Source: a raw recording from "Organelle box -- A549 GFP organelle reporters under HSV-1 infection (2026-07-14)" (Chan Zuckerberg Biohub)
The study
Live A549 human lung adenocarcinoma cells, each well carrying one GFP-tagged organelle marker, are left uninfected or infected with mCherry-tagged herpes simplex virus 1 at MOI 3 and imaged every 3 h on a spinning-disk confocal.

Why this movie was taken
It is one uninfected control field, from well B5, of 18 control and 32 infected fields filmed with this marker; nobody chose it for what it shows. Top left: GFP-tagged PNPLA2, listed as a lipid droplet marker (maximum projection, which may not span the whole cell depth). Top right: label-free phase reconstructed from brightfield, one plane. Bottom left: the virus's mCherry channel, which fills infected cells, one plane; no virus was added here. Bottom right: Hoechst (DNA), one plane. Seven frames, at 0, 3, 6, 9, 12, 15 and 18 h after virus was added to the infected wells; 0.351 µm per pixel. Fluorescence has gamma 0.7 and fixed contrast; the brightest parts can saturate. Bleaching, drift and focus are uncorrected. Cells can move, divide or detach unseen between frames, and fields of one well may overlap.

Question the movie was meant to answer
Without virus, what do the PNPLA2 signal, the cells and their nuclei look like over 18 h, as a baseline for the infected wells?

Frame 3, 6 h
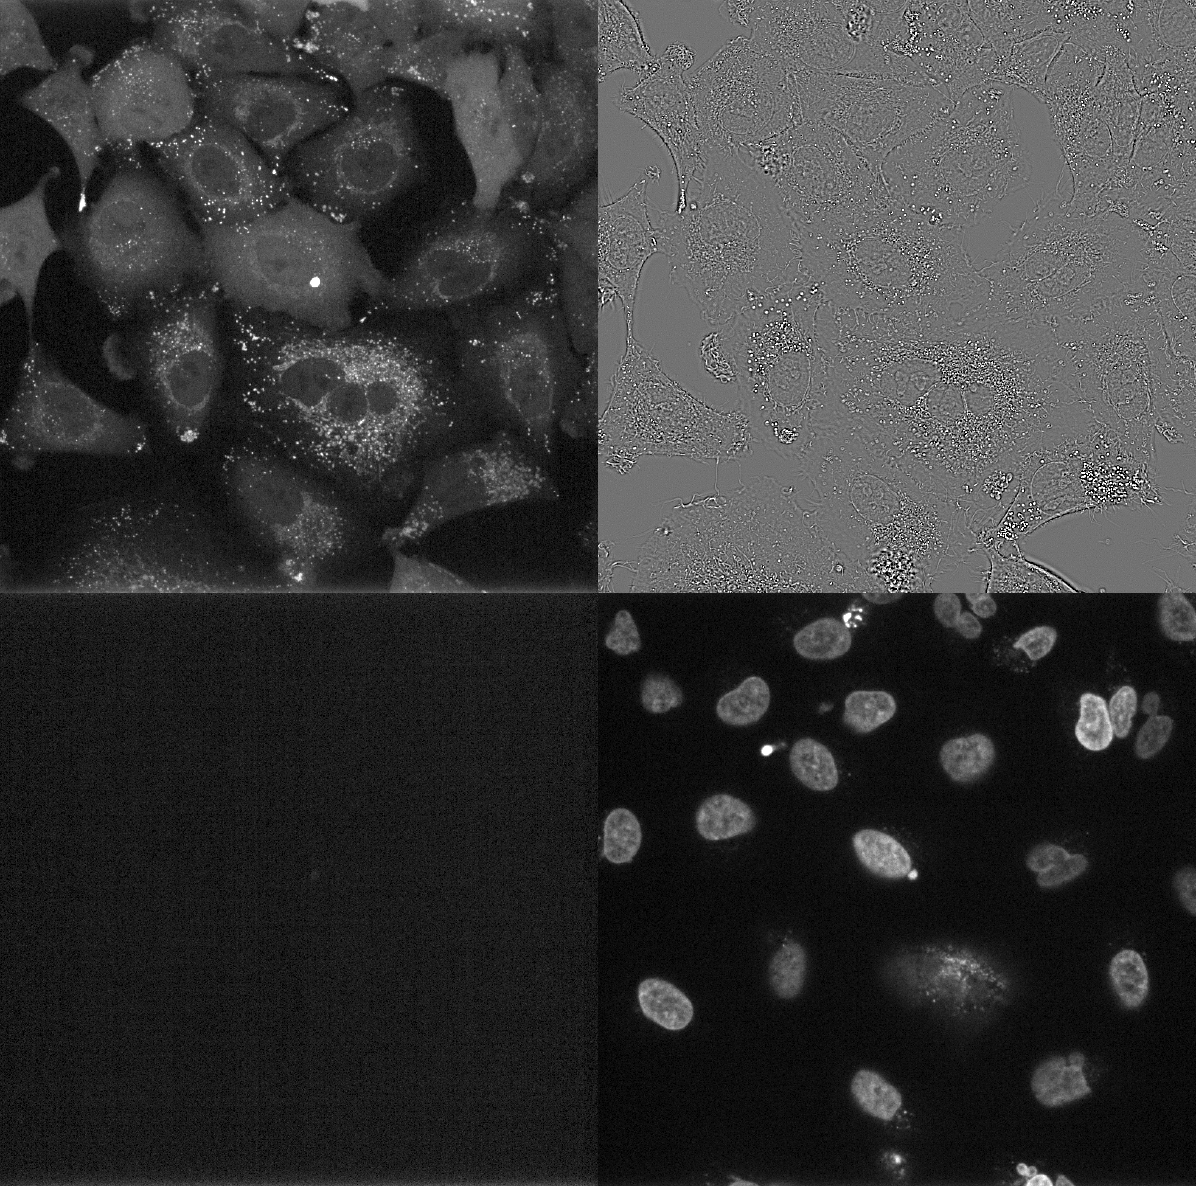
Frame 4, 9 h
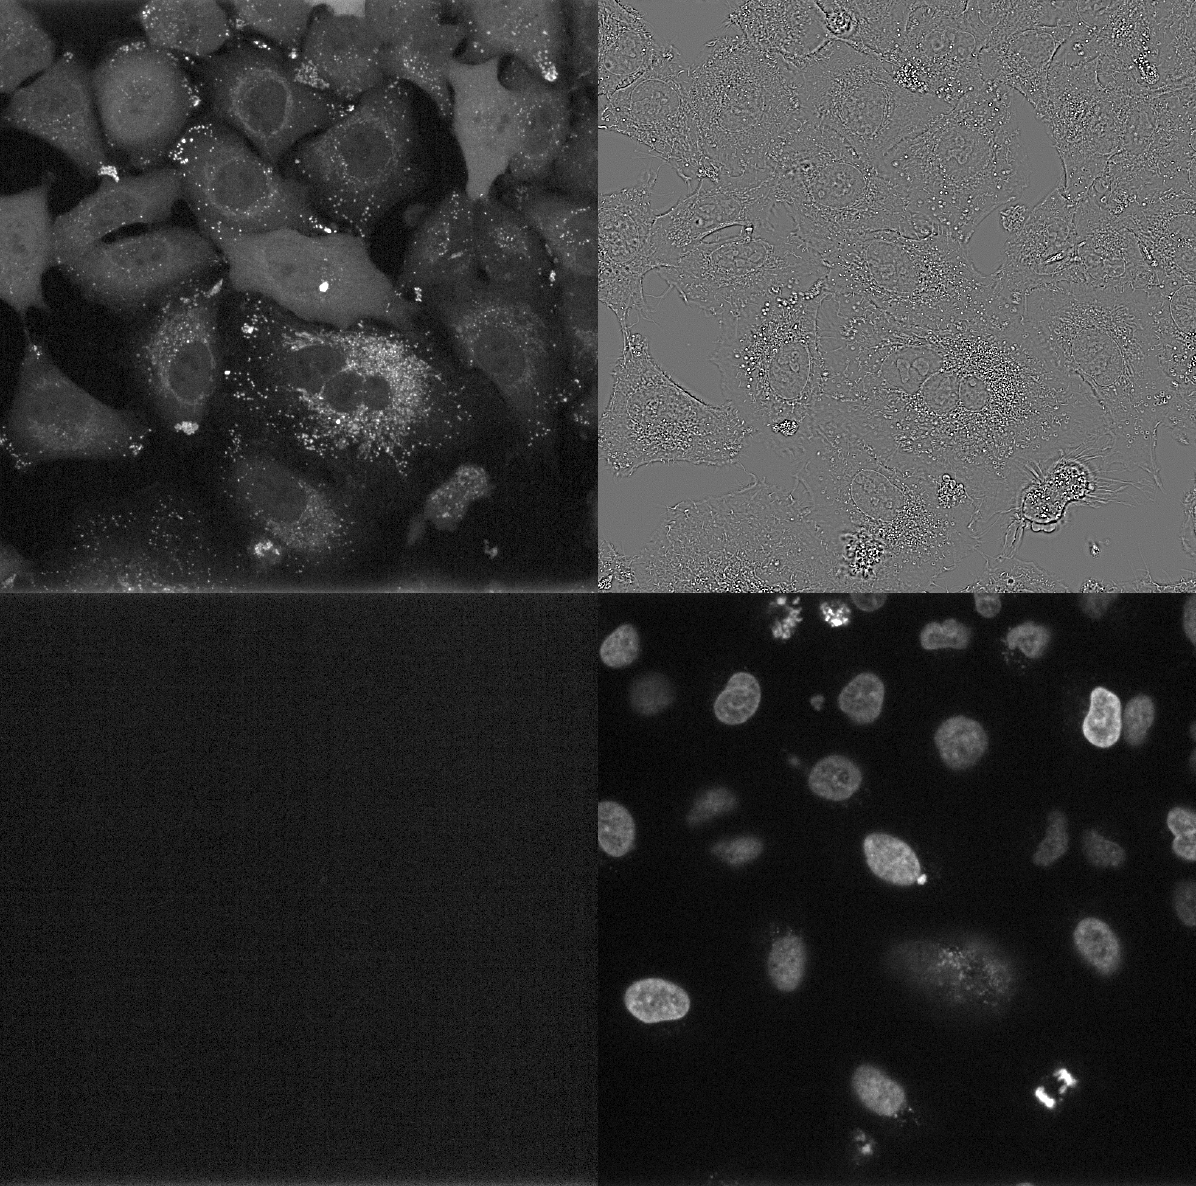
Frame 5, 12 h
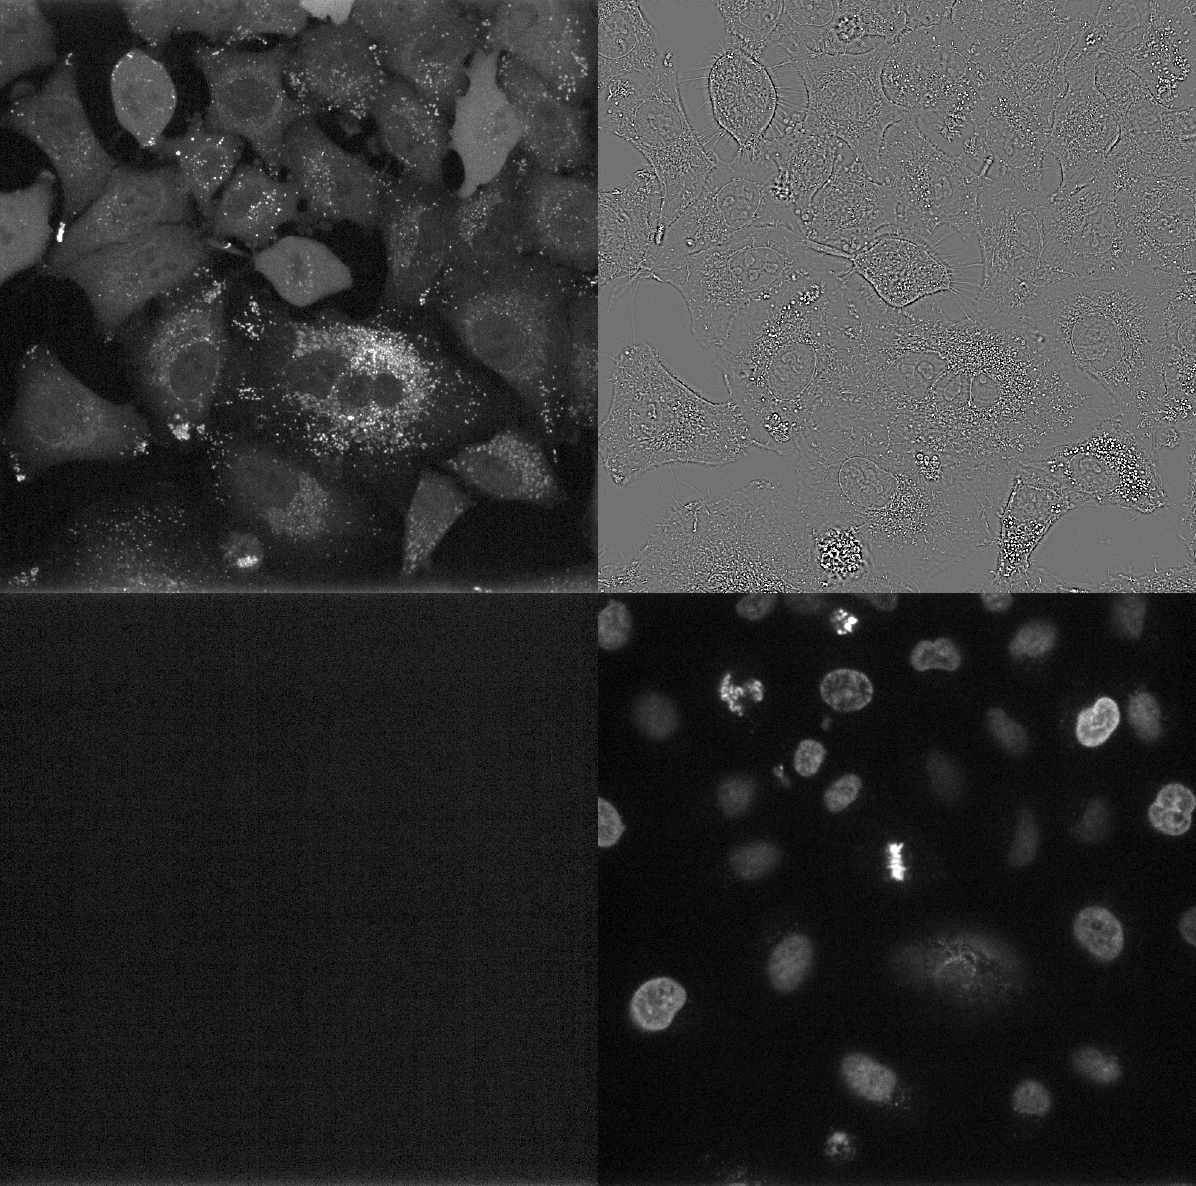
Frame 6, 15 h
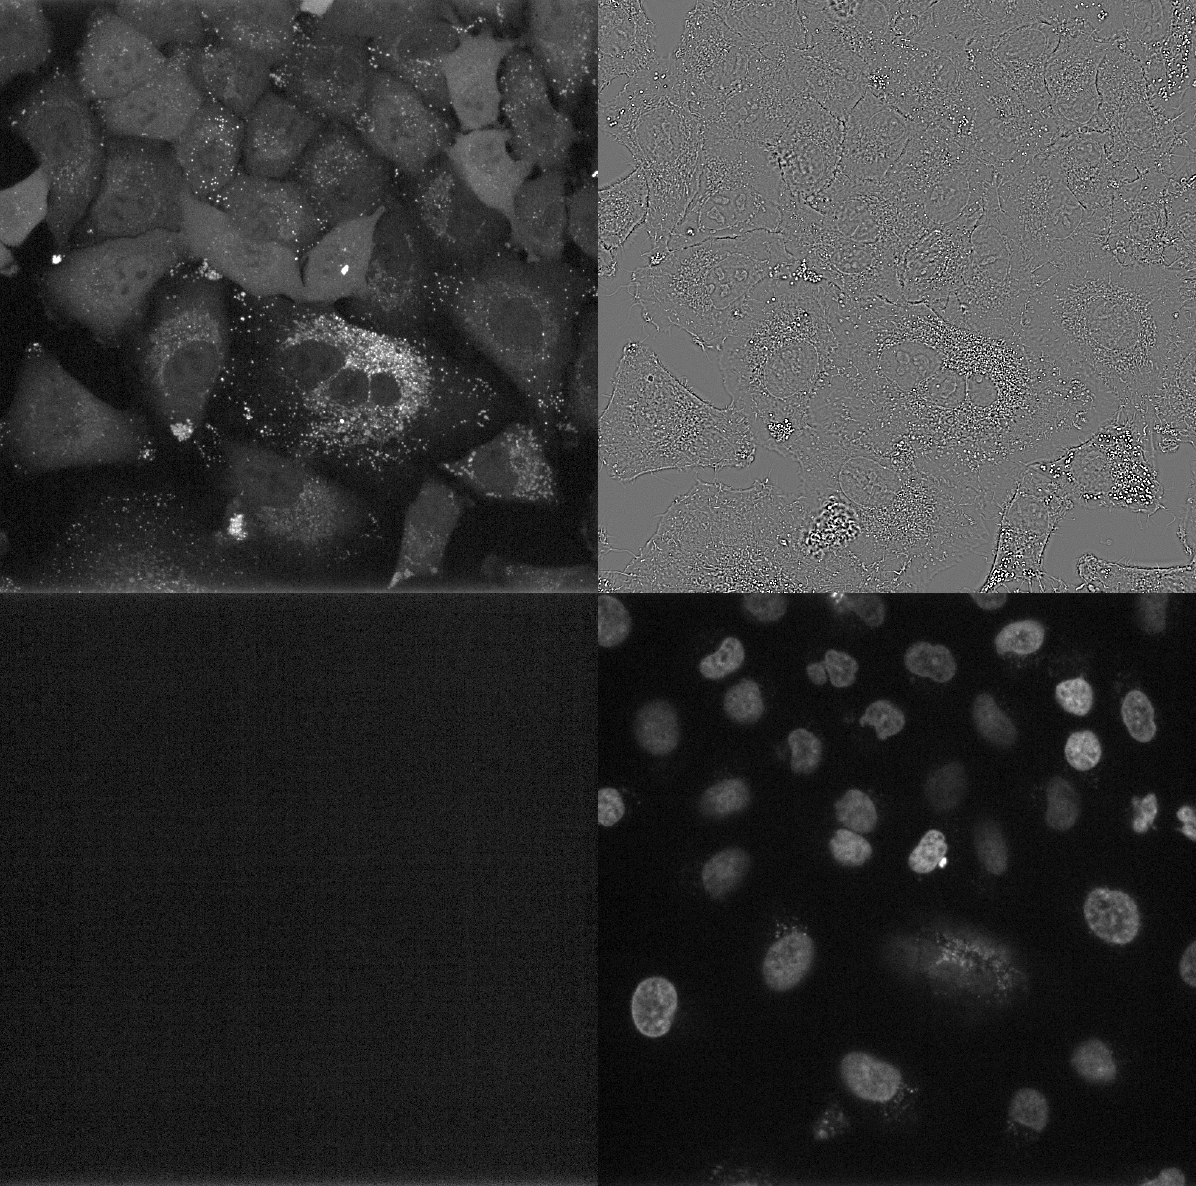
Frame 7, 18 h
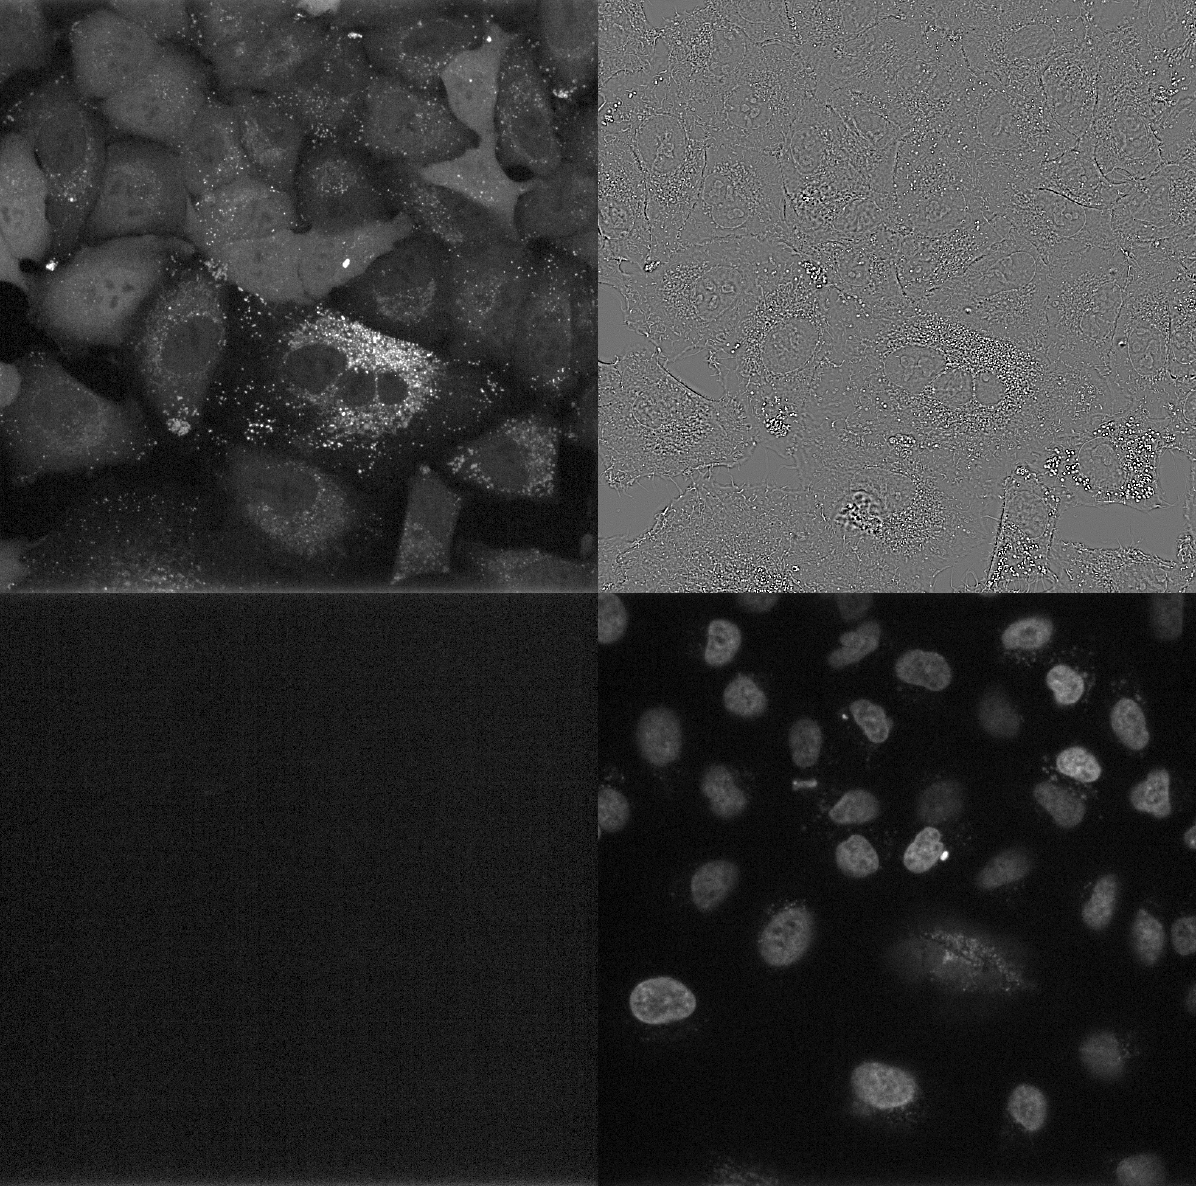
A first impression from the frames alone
Sister cells with similar punctate lipase before separation hold very different punctate PNPLA2 afterwards. Seen: at 9 h both lobes of the dividing cell carry similar total punctate PNPLA2. In the notes' measurements, one daughter has nearly twice its sister's punctate signal at 12 h and about three times at 15 and 18 h, while both keep dense phase granules. Established: PNPLA2 acts at lipid droplet surfaces, and its docking is regulated by partner and coat proteins. Inference: the sisters may set lipase docking differently after division, rather than inheriting unequal organelle loads. Daughter size, rounding overlap in projection and changing cell height are serious alternatives, and this is a single pair.

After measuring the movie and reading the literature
Two sister cells come to differ in lipase spots
In one dividing human lung cancer cell, the two daughters came to differ almost threefold in spots of a fat-digesting enzyme, and the richer daughter also held more visible granules, so the cause may be granule load rather than enzyme attachment.

The deciding tests, 3D totals at anaphase and a lipid dye, cannot be run on this movie. What follows is one division, seen every three hours.

A granule-rich A549 cell divides in an uninfected field. It is in late anaphase at 9 h and its daughters are followed to 18 h. The first reader's numbers hold: punctate GFP-PNPLA2 is equal at 9 h (0.97), then 1.70, 2.75 and 2.80 times higher in the upper-right daughter. The direction survives every setting tried, while the size varies with threshold. Per outlined area the later ratios are 1.30, 2.37 and 2.12.

The reader inferred that docking was reset after division, because the granules looked alike. They are not alike. In 3 of 3 frames after division the lipase-rich daughter has more phase granules: 103 to 64, 118 to 59 and 118 to 71. The mother's granules were polarised 84 to 34 along the later axis. At 12 h the lipase and granule ratios match, and GFP per granule is equal. An unequal share of a clustered pool is therefore my leading cause, at about 45%.

Evidence against it is real. At 9 h the granule difference, 32 to 25, is not significant, and punctate GFP is equal. Projection of rounded lobes hides signal: simulated lobes keep 39-45% of it. The same simulation shrinks a 1.7-fold gap to about 1.3-fold, but makes it vanish in only 13-17% of runs, and never hides a 2.8-fold gap. So at least part of the difference probably arose after 9 h. At 15 and 18 h each granule in the poorer sister also carries about half the GFP, although among isolated granules this holds only at 18 h. Those granules look weaker in phase too, so smaller droplets and weaker docking cannot be told apart.

Projection could also inflate the richer daughter, which lies beside a giant cell with puncta-bearing margins. The upper bound is 36% of its signal at 12 h and 14% at 18 h. The single phase plane may undercount granules.

The near-threefold gap appears in 0 of 5 other sister pairs. Four of five reach 1.5-fold at some frame, but only one does so per area. I claim nothing about A549 divisions in general.

The nearest paper opened, on T-cell lytic granules, reports random uneven partition (PMC7867409). Melanoma cells show symmetrical and asymmetrical droplet distribution around division (PMC10799373), while a cited title claims equal droplet distribution. What is left as new is one example and an untested hint of per-granule divergence.

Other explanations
1. Lipase docking set separately after division (reader's inference), about 20% as the main cause. For: 9 h equality; per-granule GFP equal at 12 h and about half in LL at 15-18 h; isolated granules at 18 h p=0.008; the simulation. Against: LL granules also look weaker in phase (47.7 v 57.6 at 15 h, 51.0 v 60.4 at 18 h), so smaller droplets give the same result; isolated granules do not differ at 15 h (p=0.60).
2. Projection overlap with the giant cell's margin, about 15%. For: the ring beside UR has punctate density 36%, 22% and 14% of UR's, an upper bound that could explain much of the 12 h excess. Against: overlap falls as the ratio rises; phase shows granules inside UR.
3. Daughter size or spreading, about 15% as the main cause. For: area ratio 1.2-1.3, total GFP 1.4-1.5; the 12 h ratio falls to 1.30 per area. Against: 2.1-2.4 remains at 15-18 h.
4. Vignetting, focus or bleaching, about 5%. Median diffuse GFP is similar (93 v 90 at 15 h); reference cells do not drift in step. The single phase plane can undercount LL.

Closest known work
Nearest opened: PMC7867409 (passages). Lytic granules split unevenly in about 20% of dividing human CD8+ T cells by random partition. Same: unequal granule load between sisters. Differs: T cells, lytic granules, measured in telophase with many cells. Left as new: only the single A549 PNPLA2 example and its hint of a later per-granule gap.
PMC10799373 (passages): symmetrical and asymmetrical lipid droplet distribution between nascent extremities of melanoma cells around division. Differs: cell extremities, no PNPLA2. It cites Huang et al. 2023, "Equal distribution of lipid droplets in daughter cells is regulated by microtubules" (title only; not found), which points against unequal inheritance as the rule.
PMC12829991 (passages): uneven cytoplasm division in colon cancer cells, tied to daughter size. Differs: cytoplasmic dye.
PMC11721518 (passages): DFCP1 recruits ATGL/PNPLA2 to droplets in starved cells; no sisters.
PMC2663816 (passages): clonal cells vary in droplet load through insulin signalling; no sister pairs.
PMC3669214 (passages): PNPLA2-GFP droplet-targeting motifs; no division.

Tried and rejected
Threshold, filter scale or outline as the whole cause: rejected. Vignetting: rejected. Equal phase granules in both daughters at 12-18 h: rejected.
My first dismissal of the 9 h equality was too strong. The projection does lose signal: simulated round lobes keep 39-45% of the flat-cell punctate signal, against about 37-40% observed. A second mitotic cell fell to 38% of its total projected GFP between 9 and 12 h, but its outlines include some neighbour area. Yet the simulation shows a 1.7x gap would usually still be visible.
Repetition in other pairs was partly rejected: much of it follows outlined area. In 1 of 5 other pairs (A, 12 h) the granules ran opposite to the GFP, on counts of 3 and 4.
Nucleus-centred discs: median ratio 1.4-1.7 between any two cells of a field, 8-19% at 2.7 or more; they include neighbours.

